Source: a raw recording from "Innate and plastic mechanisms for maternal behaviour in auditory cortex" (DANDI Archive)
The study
The authors image calcium in excitatory or inhibitory neurons of the auditory cortex of female mice while playing pure tones, recorded pup distress calls and calls morphed in tempo. They ask how much of the cortex's sensitivity to pup calls is innate and how experience with pups and oxytocin shape it.

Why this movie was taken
It is one of many recordings, collected to compare responses to calls before and after experience with pups. Mouse NV21 (C57BL/6) is a pup-naive virgin female at baseline, before co-housing with a mother and litter; she was also imaged later. Two-photon imaging in vivo, one grey panel: a calcium indicator (type not recorded) in excitatory neurons, brighter as calcium rises with firing. The session name lists calls 71b and 61f (prototypical, with the most common interval between syllables) and j21 (non-prototypical). Sound times are not stored, so no change can be tied to a particular call. The clip is raw frames 501-734 of 1220, about 0.26 s apart, 59 s in all, with a centred running mean of 3 frames (0.8 s), slight smoothing and fixed contrast (gamma 0.7). Motion and bleaching are not corrected; scale and orientation are not recorded. The excerpt was not chosen for its content and may be uneventful.

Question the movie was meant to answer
Which excitatory neurons, if any, change in brightness while pup calls are played to a naive female, when, and how alike are they?

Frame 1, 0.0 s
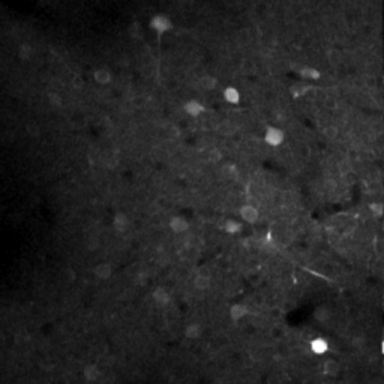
These are excitatory neurons in the auditory cortex of a living, pup-naive female mouse, embedded in a mesh of dendrites and axons and threaded by blood vessels, which probably account for the dark gaps. When such a neuron fires, voltage-gated channels let calcium into the soma, the indicator binds it and brightens within a fraction of a second, then dims over about a second or more as pumps clear the calcium. In other work, auditory cortical neurons respond sparsely and selectively to sound, so during pup calls one would expect a few cells to flash briefly rather than the whole population. The experiment asks which cells do this before maternal experience.

At this moment most somata are dim, and several appear as rings because the indicator fills the cytoplasm but is kept out of the nucleus, as expected in a quiet, healthy cell. A handful are bright and evenly filled, nucleus included. Those may be firing, but strong expression or indicator leaking into the nucleus, common in overfilled cells, would look the same; only change over time can tell. Bright slivers among the somata are probably dendrite or axon segments crossing the plane, and one neuron shows a long process leaving its soma.

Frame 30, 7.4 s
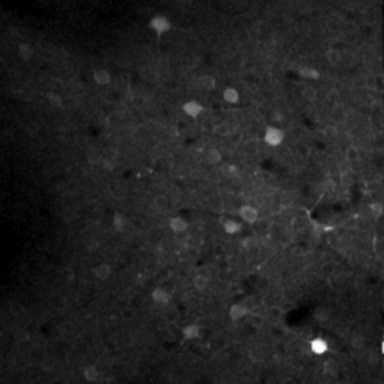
Activity here is sparse and staggered: individual neurons and neurites light up at different times while most somata stay steady. By 1.3 s the neuron with the long process has calcium rising along that process and a second, sideways one, then fading over the next few seconds. This fits a short burst of spikes invading its dendrites, where the small volume lets calcium climb steeply. A dim neuron lower in the field brightens along with its short processes at about 1.3 s and again near 6.1 s, but a dim soma beside it sharpens and blurs in step, so a small focus shift may account for part of this.

The slivers bright at the start fade within seconds, so they were active neurites rather than just well-filled ones. By 7.4 s a branched process, probably a dendrite, lights up beside a dark vessel; its soma may lie out of plane, and a local dendritic spike is also possible.

Of the evenly filled somata, one oval cell dims gradually, perhaps as earlier firing subsides, though slight focus drift could contribute. The large angular one barely changes, favouring strong expression or nuclear filling. The brightest dips just below saturation near 5 s and is back by 6.1 s as its process toward the vessel lights, so it probably fires too.

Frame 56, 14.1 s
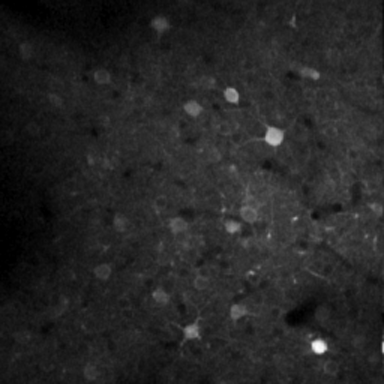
Activity now comes in two small clusters rather than strictly one cell at a time. Near 10.8 s a quiet ring-shaped neuron brightens with its processes while its nucleus stays dark, showing that a cell with indicator excluded from the nucleus responds readily. Two nearby somata brighten with it, and all three are subsiding by 11.8 to 13.1 s.

By 14.1 s a different set is active, with staggered onsets. The oval neuron rises modestly from about 12.5 s and peaks near 13.8 s. A star-shaped cell, the dim lower neuron seen earlier, lights up into its dendrites from about 13.3 s, and the large angular neuron follows from 14.1 s. Scattered neurites flash, including slivers that were bright at the start. Most somata stay flat, so a focus shift is unlikely. Shared input, from sound or a spontaneous network event, could recruit each group, but so could chance.

The angular neuron therefore does fire, so its steadiness earlier meant only quiet. The saturated soma's process brightens around 8.4 to 9.7 s, suggesting renewed activity. The branched process beside the vessel has faded by 9.7 s, as a transient should.

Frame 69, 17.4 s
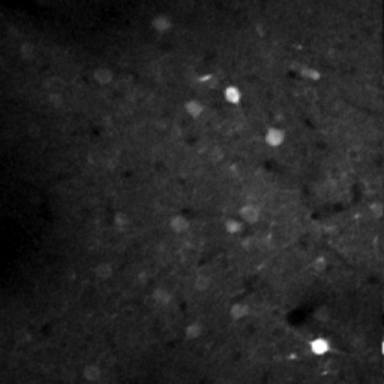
Firing passes from one set of neurons to another, with each cell on its own schedule. The angular neuron peaks near 14.6 s, then its dendrites fade into the background by 17.4 s while its soma is still dimming. This is expected because thin processes, with more membrane per volume, clear calcium faster. The star-shaped cell and many of the flashing neurites also subside.

The saturated neuron dims just below saturation by about 15 s, then by 15.9 s its soma is back at the ceiling and processes light on opposite sides, so it fires a new burst; the processes have largely faded by 17.4 s. Around 16.9 s the oval neuron brightens with thin dendrites, far above its small rise near 13.8 s. A neurite flashes nearby, and a small soma near the vessel lights up. The oval cell's rim is brightest first, and its centre fills in by 17.4 s, probably as calcium spreads into a nucleus containing some indicator. Its renewed rise supports reading its initial dimming as decay after firing.

These staggered onsets argue against a single population-wide response, though different calls could recruit different cells.

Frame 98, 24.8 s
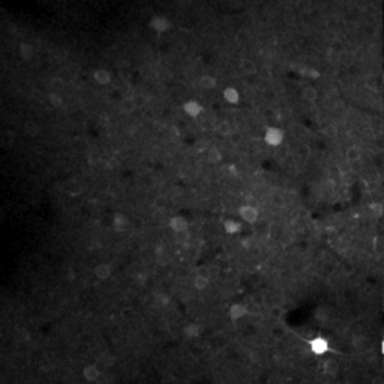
The oval neuron and its neighbour fire in succession rather than together. As the oval cell dims from 17.4 s, the neighbour, still modest then, is bright by 18.7 s, with calcium filling thin dendrites on opposite sides. Those dendrites fade by 20.0 s, but both somata decline over several seconds, and the neighbour remains above its 17.4 s level at 24.8 s. That tail outlasts the second or so expected after a brief burst. Both cells are evenly filled, so slow clearance from the nucleus or calcium buffering by abundant indicator could explain it, as could continued low-rate firing.

The saturated neuron repeats its activity: its processes, one running toward the vessel, light up at 21.0 s, fade by 22.3 s and light again at 23.6 s, suggesting two bursts. The other neurons stay near baseline, including the angular one. Several ring-shaped somata look crisper by 24.8 s, more likely from a slight focus shift than firing.

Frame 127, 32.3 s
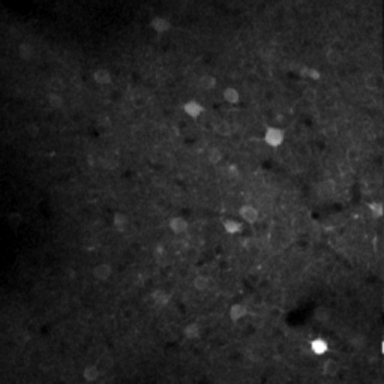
Several separated neurons now fire close together, the most synchronous activity in this stretch. Near 28.7 s the oval cell's neighbour, diamond-shaped, sends calcium along a long, curved dendrite, a neuron at the field edge beyond the vessel brightens with its process, and the star-shaped cell lights several radiating dendrites. The flashing neurites include the slivers that were bright at the start and relit near 14 to 15 s, so part of this set has been recruited together before. Most other somata stay flat, arguing against a focus shift. This repetition makes shared input, from a call or spontaneous cortical activity, likelier than chance, though its source is unknown.

The long dendrite and radiating processes largely fade by 29.7 s, whereas the edge neuron declines more slowly and is still above its earlier level at 32.3 s, perhaps from a stronger burst. The oval soma dims throughout, consistent with slow calcium clearance after earlier firing.

The saturated neuron's straight processes are lit faintly at 26.1 s and fade by 28.7 s. A beaded process curving away from it brightens from about 27.4 to 28.2 s and may belong to it or to a passing neurite. Separate neurites flash at 31.0 s, and by 32.3 s the angular neuron brightens slightly, possibly with renewed weak firing.

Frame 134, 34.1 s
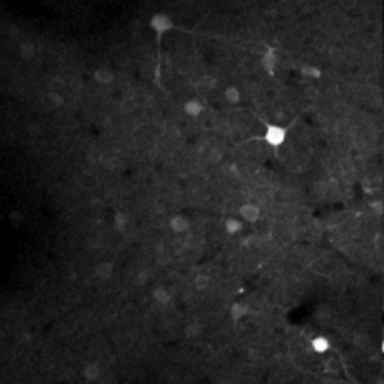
The angular neuron fires its strongest burst of the movie so far, together with an elongated, blurred structure with fine branches, probably part of a neuron lying mostly out of plane. The star-shaped cell that fired just before the angular cell near 14 s shows no comparable burst this time, so that pairing is not repeated. From 32.5 s calcium fills the angular cell's radiating dendrites; a long, thin process extending beyond them, possibly its own, lights up with them. The finer branches fade from about 33.3 s while the soma brightens to saturation and stays there at 34.1 s, again fitting faster clearance from thin processes. The slight brightening at 32.3 s was probably this burst's onset, smeared by frame averaging.

The neuron with the long process follows about a second later, lighting both processes strongly by 33.5 s, as it did at 1.3 s. The beaded process curving away from the saturated neuron also brightens then, but that soma grows no brighter, so the process may belong to another neuron. This is recruitment in succession, with most other somata unchanged; its source, a call or spontaneous activity, is unknown.

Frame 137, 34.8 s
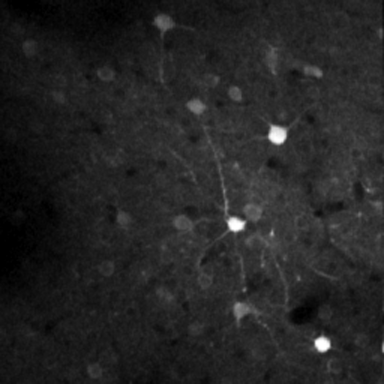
A centrally placed neuron now fires, joining the succession as the earlier cells subside. Its soma climbs from modest brightness at 34.1 s to near saturation by 34.8 s. One long dendrite is faintly lit from 34.3 s, and shorter ones on other sides follow as they rise above background. Calcium in many branches at once fits spikes from the soma back-propagating through the tree. They travel in milliseconds, too fast to follow here, so the gradual rise probably reflects continued spiking plus frame averaging. A beaded process running to the edge of the dark vessel lights in step with these branches and is probably another of them, leaving and re-entering the plane.

The lower cell brightens modestly, with a beaded process beside it whose owner is unclear. The slivers that lit up near 28.7 s relight more weakly, suggesting that part of that set is recruited again. The tissue slides sideways by about a third of a soma's width, so some fine processes may simply have entered the plane; the central soma's large rise, while most others stay steady, argues for real firing there.

The angular neuron's dendrites fade further while its soma stays bright, and the curved process beside the saturated cell fades.

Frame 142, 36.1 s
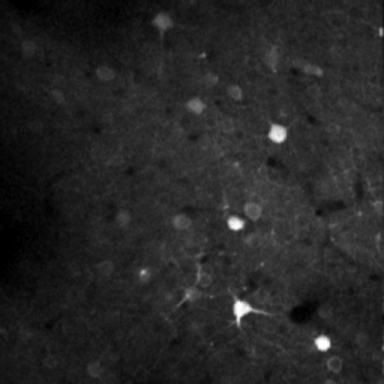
The lower cell now fires its own strong burst, so activity moves on from the central neuron about a second after that cell's peak. Its soma is still modest at 35.1 s, begins rising by 35.3 s and nears saturation by 36.1 s, as calcium fills a thick dendrite toward the dark vessel and shorter ones on other sides. This stepwise climb suggests sustained spiking, smoothed by frame averaging.

From about 35.6 s a neuron beside it that was invisible before appears with processes on opposite sides, and by 35.8 s a small spot, perhaps the edge of an out-of-plane soma, lights up farther away. Local connections or shared input could recruit them in turn. The tissue is still moving, however, reaching its largest displacement near 36.4 s, over a third of a soma's width, while a dim soma and the star-shaped cell close by sink almost out of view. The plane has therefore changed here, and some of these new signals may be cells entering it; the lower cell, visible throughout, rises far too much for that.

The central neuron's dendrites largely fade while its soma stays bright, again fitting faster clearance from thin processes.

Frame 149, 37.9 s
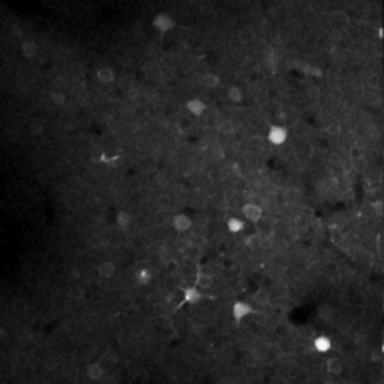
Activity shifts from the lower cell to the neuron beside it, which grows from its faint onset at 35.6 s to a peak near 37.4 s and stays bright at 37.9 s, with signal in several dendrites. The tissue is displaced over the same period, and this soma's brightness follows the displacement, so entry into the plane probably adds to its rise. Its curved dendrite running past a ring-shaped cell nevertheless peaks near 36.6 s and is fading while the soma is at its brightest. That order fits a calcium burst, with faster clearance from thin processes, better than movement alone. The ring-shaped cell stays dim, so the change is cell-specific.

The lower cell's soma falls from saturation to modest brightness within about 1.8 s, along with its dendrites, so its strong firing has probably stopped. The central and angular somata decline too, but more gradually. Differences in calcium buffering, indicator level or residual spiking could set these rates.

The small spot peaks near 37 s inside a dim, rounded halo, supporting a soma mostly out of plane, and then dims. From about 37.4 s a short, branched neurite flashes far from this group; its parent cell is not evident.

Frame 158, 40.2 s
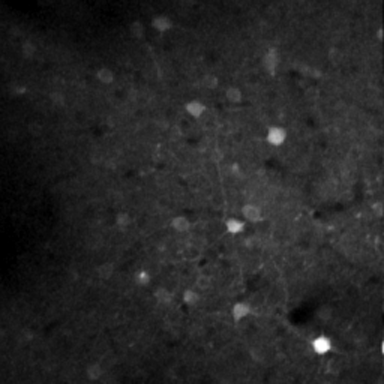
The central neuron fires again at the end of this interval, about five seconds after its last burst, while the previous burst subsides. Its soma dims until about 39.9 s, then brightens by 40.2 s as a long, thin dendrite and a process on the opposite side light up. The soma and processes brighten together, which fits new spikes invading the tree. The beaded process along the vessel edge becomes visible with them, as in the first burst, supporting its place in this tree. The saturated neuron's process toward the vessel strengthens from about 39.4 s. The two cells may share input, though one overlap cannot exclude chance.

The neuron beside the lower cell loses most of its dendritic signal by 38.9 s, ahead of its soma, and the branched neurite also fades. The small spot with its halo brightens again near 39.2 s, so the cell beneath it probably fires a second burst. From 38.9 s a beaded process near the neuron with the long process flashes, peaking near 39.4 s. It probably belongs to a dim adjacent soma. The tissue is sliding back toward its earlier position, which may explain other faint somata appearing, but not the central cell's coordinated rise.

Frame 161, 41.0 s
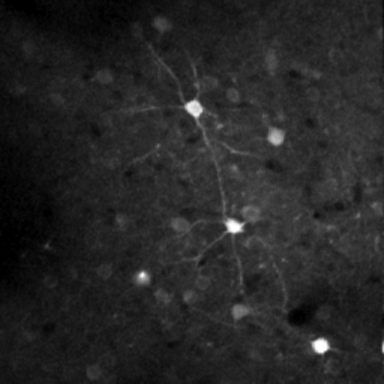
The central neuron's second burst strengthens, and the diamond-shaped neuron near the far end of its long dendrite, the upper neuron, joins within about half a second. The central soma saturates as calcium fills dendrites on several sides. The upper neuron brightens slightly by 40.5 s, then sharply by 40.7 s, with dendrites radiating in several directions and still strengthening at 41.0 s. This fits somatic spikes back-propagating through each tree. At 40.7 s the upper soma's rim is brighter than its centre, as expected if calcium rises first in cytoplasm. Curved segments beyond it light up in step, so they are probably its own branches re-entering the plane.

The two trees overlap along the central cell's long dendrite, but this does not establish a synapse. Shared input is at least as likely. The small spot joins as well, reaching its brightest level so far at 41.0 s, so at least three separated cells are active together. The central cell's probable branch along the vessel edge brightens and then begins fading, along with the saturated cell's process. The angular soma near the upper cell stays nearly steady, so recruitment remains selective.

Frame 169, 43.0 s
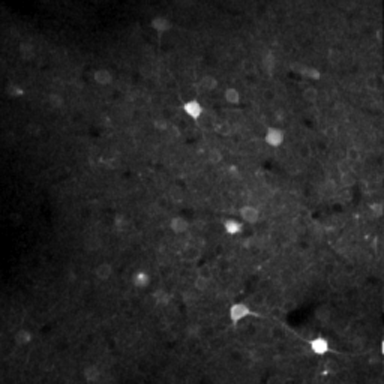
The paired burst of the central and upper neurons ends, and firing moves to the lower cell near the dark vessel. The central neuron's dendrites have mostly faded by 41.7 s, while the upper neuron's nearer branches last until about 42.2 s, consistent with its later start. Both somata stay bright, the central one dimming slightly, again fitting slower clearance from the larger volume. The small spot dims too.

The lower cell is modest through 42.2 s, then brightens by 42.8 s and further by 43.0 s, about seven seconds after its first strong burst. Its rim is brighter than its centre, as expected while calcium rises in the cytoplasm ahead of the nucleus. Its process meets the line of the saturated neuron's, which strengthens too; the two may share input, but overlap in one plane does not show a synapse.

Elsewhere the same short, branched neurite that flashed near 37.9 s flashes again from 41.7 s and is fading by 42.8 s, so its unseen parent, or the branch itself, is repeatedly active. A spot beside the saturated neuron appears by 41.2 s and persists, so either activity or slight focus drift could explain it.

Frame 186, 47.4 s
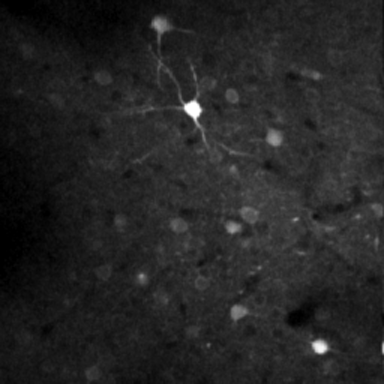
Activity returns to the upper neuron, which fires at least two bursts just after the neuron with the long process. First the lower cell and the small spot peak together near 43.5 s, and both then decline while the upper soma dims. By 45.1 s calcium fills the long-process cell's descending and sideways processes, while the upper cell's own dendrites are still barely lit. By 45.8 s the upper soma saturates and its dendrites light on all sides. They weaken at 46.6 s and brighten again by 47.4 s, so this is probably renewed spiking rather than slow decay. The soma stays saturated and cannot show the gap.

The two cells' processes cross, and they fire less than a second apart, which fits shared or sequential input but does not show a synapse. The angular neighbour stays steady, arguing against a focus shift.

The central soma keeps dimming without relighting its dendrites. The lower cell brightens slightly again near 46.5 s, possibly with a weak burst, before declining. Short neurites flash near the vessels from about 45.8 s, without an evident parent soma.

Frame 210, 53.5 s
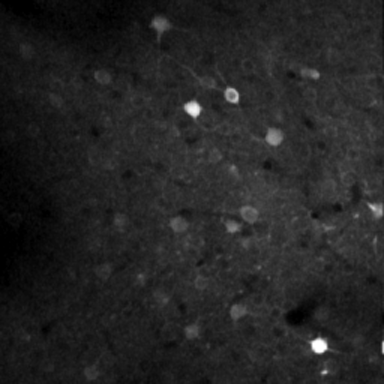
Firing passes from the upper neuron to the saturated neuron, then to two well-separated cells. The upper neuron's dendrites are mostly dark by 48.4 s, so its second burst has ended, yet its soma remains very bright through 53.5 s, again fitting much slower clearance from a large, indicator-rich cell body. At 49.4 s a branched process beside the vessel flashes, without a clear parent soma.

The saturated neuron's soma dips just below saturation near 49 s and returns to it by about 50 s; by 50.4 s processes light on several sides, then fade over the next two to three seconds. The process toward the lower cell brightens while that cell's soma stays dim, so this process belongs to the saturated neuron.

By 53.5 s the oval neuron, quiet and ring-like by now, fires again, more than half a minute after its burst near 17 s. It brightens sharply with thin dendrites while its nucleus stays darker, as expected for cytoplasmic calcium. The edge neuron also brightens, a segment near it having lit by 52.5 s. The angular neuron stays steady, so recruitment remains selective; shared input or chance could explain the overlap.

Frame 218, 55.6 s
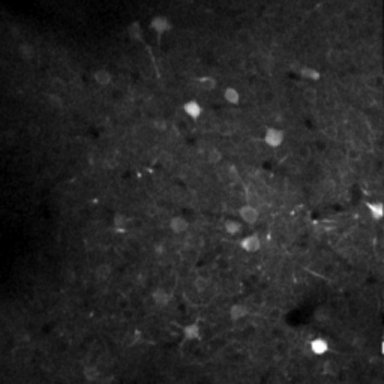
Many separated neurons and neurites now become active almost together, among the broadest recruitments so far. By 55.3 s a previously dim soma among the central cluster brightens sharply, one side most, as expected if cytoplasmic calcium rises around a still-dark nucleus. The edge neuron, which had dimmed by 54.5 s, brightens again, and the star-shaped cell lights radiating dendrites. Neurites flash near the vessels and across the field. The star-shaped cell, the edge neuron and several of the same neurites also lit together near 28.7 s, and some of those neurites near 0 and 14 to 15 s. A partly shared set is therefore recruited repeatedly, which makes common input, from a call or spontaneous cortical activity, likelier than chance, though its source is unknown. The tissue is nearly still and the angular soma steady, arguing against movement.

Slightly earlier, by 54.8 s, a dim soma beside the neuron with the long process appears with its own beaded process, supporting its suggested ownership of the 39.4 s flash. The oval neuron loses its dendritic signal by 54.3 s; its rim then dims and its centre evens out, probably as calcium equilibrates with a nucleus containing some indicator.

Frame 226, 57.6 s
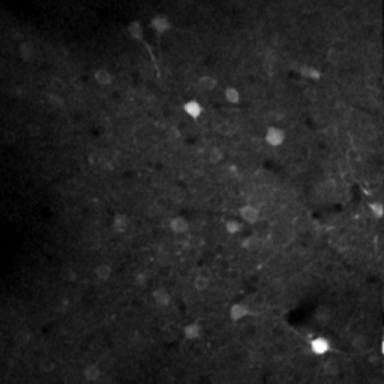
The broad recruitment ends within about a second, as expected for a brief shared event rather than sustained population firing. Most of the scattered neurites near the vessels weaken by 56.3 s and are nearly gone by 56.8 s, and the star-like cell loses its radiating dendrites while its soma dims. The central-cluster soma also drops sharply by 56.3 s, much faster than the evenly filled cells. A short burst and little indicator in its nucleus could explain this, though slight movement out of plane may add to it. The edge neuron and the upper neuron stay bright longer.

Firing then returns to a few cells. The lower cell brightens modestly from about 56.6 s with its dendrite toward the dark vessel, and by 57.6 s the saturated neuron's process on that side lights up. The dim soma's beaded process, dark by 56.6 s, is visible again with its soma by 57.3 s. This fits a second burst, but focus drift is possible.

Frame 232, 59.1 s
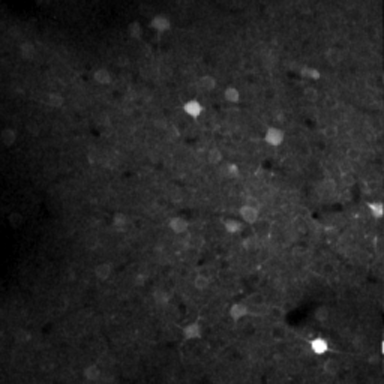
The saturated neuron completes another short burst while most of the population stays quiet. Its process toward the dark vessel strengthens at 57.9 to 58.1 s, then weakens by 59.1 s, with only short stubs left near the soma, as expected when spiking stops and thin branches clear calcium first. The dim soma and its beaded process are already fading by 57.9 s, supporting a brief second burst.

The edge neuron, which had been declining until about 58 s, brightens by roughly half by 59.1 s while small bright structures near it stay level, so it is probably starting a new burst as the clip ends. From about 58.4 s faint ring-shaped somata and dark, cell-sized profiles emerge across the field together, which fits a slight focus shift better than firing. The star-shaped cell and its short processes reappear by 59.1 s, but with this shift under way that cannot be counted as firing.

Over the whole minute, a small set of neurons fired repeatedly on differing schedules, with occasional near-synchronous recruitment. Without sound times, this cannot show which events were responses to calls.

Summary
Excitatory neurons in the auditory cortex of this naive mouse fire sparsely. Spikes admit calcium and the indicator brightens in soma and dendrites, then dims as pumps clear it. Over 59 s a small set of cells fired repeatedly while most somata, many with dark nuclei, stayed dim. The long-process neuron fired at 1.3, 33.5 and 45.1 s, and the angular neuron (called large or squarish at times) at 14.1 and 32.5 s. The oval cell fired at 13.8, 16.9 and 53.5 s. Its neighbour, the diamond-shaped "upper" neuron, fired at 18.4, 28.7, 40.7, 45.8 and 47.4 s. From 34.8 to 37.9 s activity passed through the central cell, the lower cell and the cell beside it, while the tissue moved by over a third of a soma's width. The central and upper cells overlapped near 41 s, and the lower cell fired again at 43 s. The saturated neuron's processes showed recurrent bursts. Near 14, 28.7 and 55.6 s a partly shared set of cells and neurites lit together. Dendritic signals usually faded within a second or two, and somata often took longer.

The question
The movie answers this partly. It shows clearly that roughly a dozen or more neurons change brightness, and when. The cells are alike in rising quickly and lighting their dendrites, but they differ in timing, repetition and somatic decay: half-decay took about 0.5 s in the central-cluster soma and over 3 s in the angular cell. The star-shaped cell fired just before the angular one near 14 s but showed no comparable burst at 32.5 s, so they are not a fixed pair. The star-shaped and edge neurons did rise together twice, near 28.7 and 55.6 s, with some of the same neurites. The cell beside the lower cell may owe part of its brightening near 37 s to entering the plane. Without sound times, the movie cannot show which events, if any, were responses to calls or preferences among them, and it cannot separate innate from learned sensitivity. Sparse firing itself agrees with awake rat auditory cortex, where sounds drive high rates in under 5% of neurons at any instant [PMC2214813].

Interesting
Dendrites and somata report different time courses. The upper neuron's dendrites are mostly dark by 48.4 s, yet its soma is still bright at 59.1 s. Fast clearance from thin branches and indicator buffering in the soma probably explain this, but continued low-rate firing could too. I am confident of the difference, less so of the cause. Cell-attached recording during imaging would test it.

A set of neurites, bright when the clip opens, relights near 14 to 15, 28.7 and 55.6 s, and more weakly at 34.6 s, partly with the star-shaped cell. This suggests a recurring ensemble with common input, from sound or from spontaneous network activity. I am confident that the same neurites return, not of why. Aligning the recording to stored sound times would decide.

Several of the most active cells are evenly filled, nucleus included, and the saturated, upper and angular somata are again among the brightest in another baseline recording of this mouse. Strong activity or overexpression could account for this; in cultured cortical neurons nuclear accumulation of one indicator family, GCaMP, goes with higher expression and disturbed calcium signalling [PMC5904127], though the indicator here is not recorded. I am moderately sure of the pattern, since bright cells are easier to notice. A nuclear marker, an expression measure and tuning compared between filled and ring-shaped cells would help.

Some neurites flash without an evident active soma, such as the branched one at 37.9 and again at 42.0 s. Local dendritic spikes or an out-of-plane parent are possible, and I cannot choose. Fast volumetric imaging with sparse labelling would distinguish them.

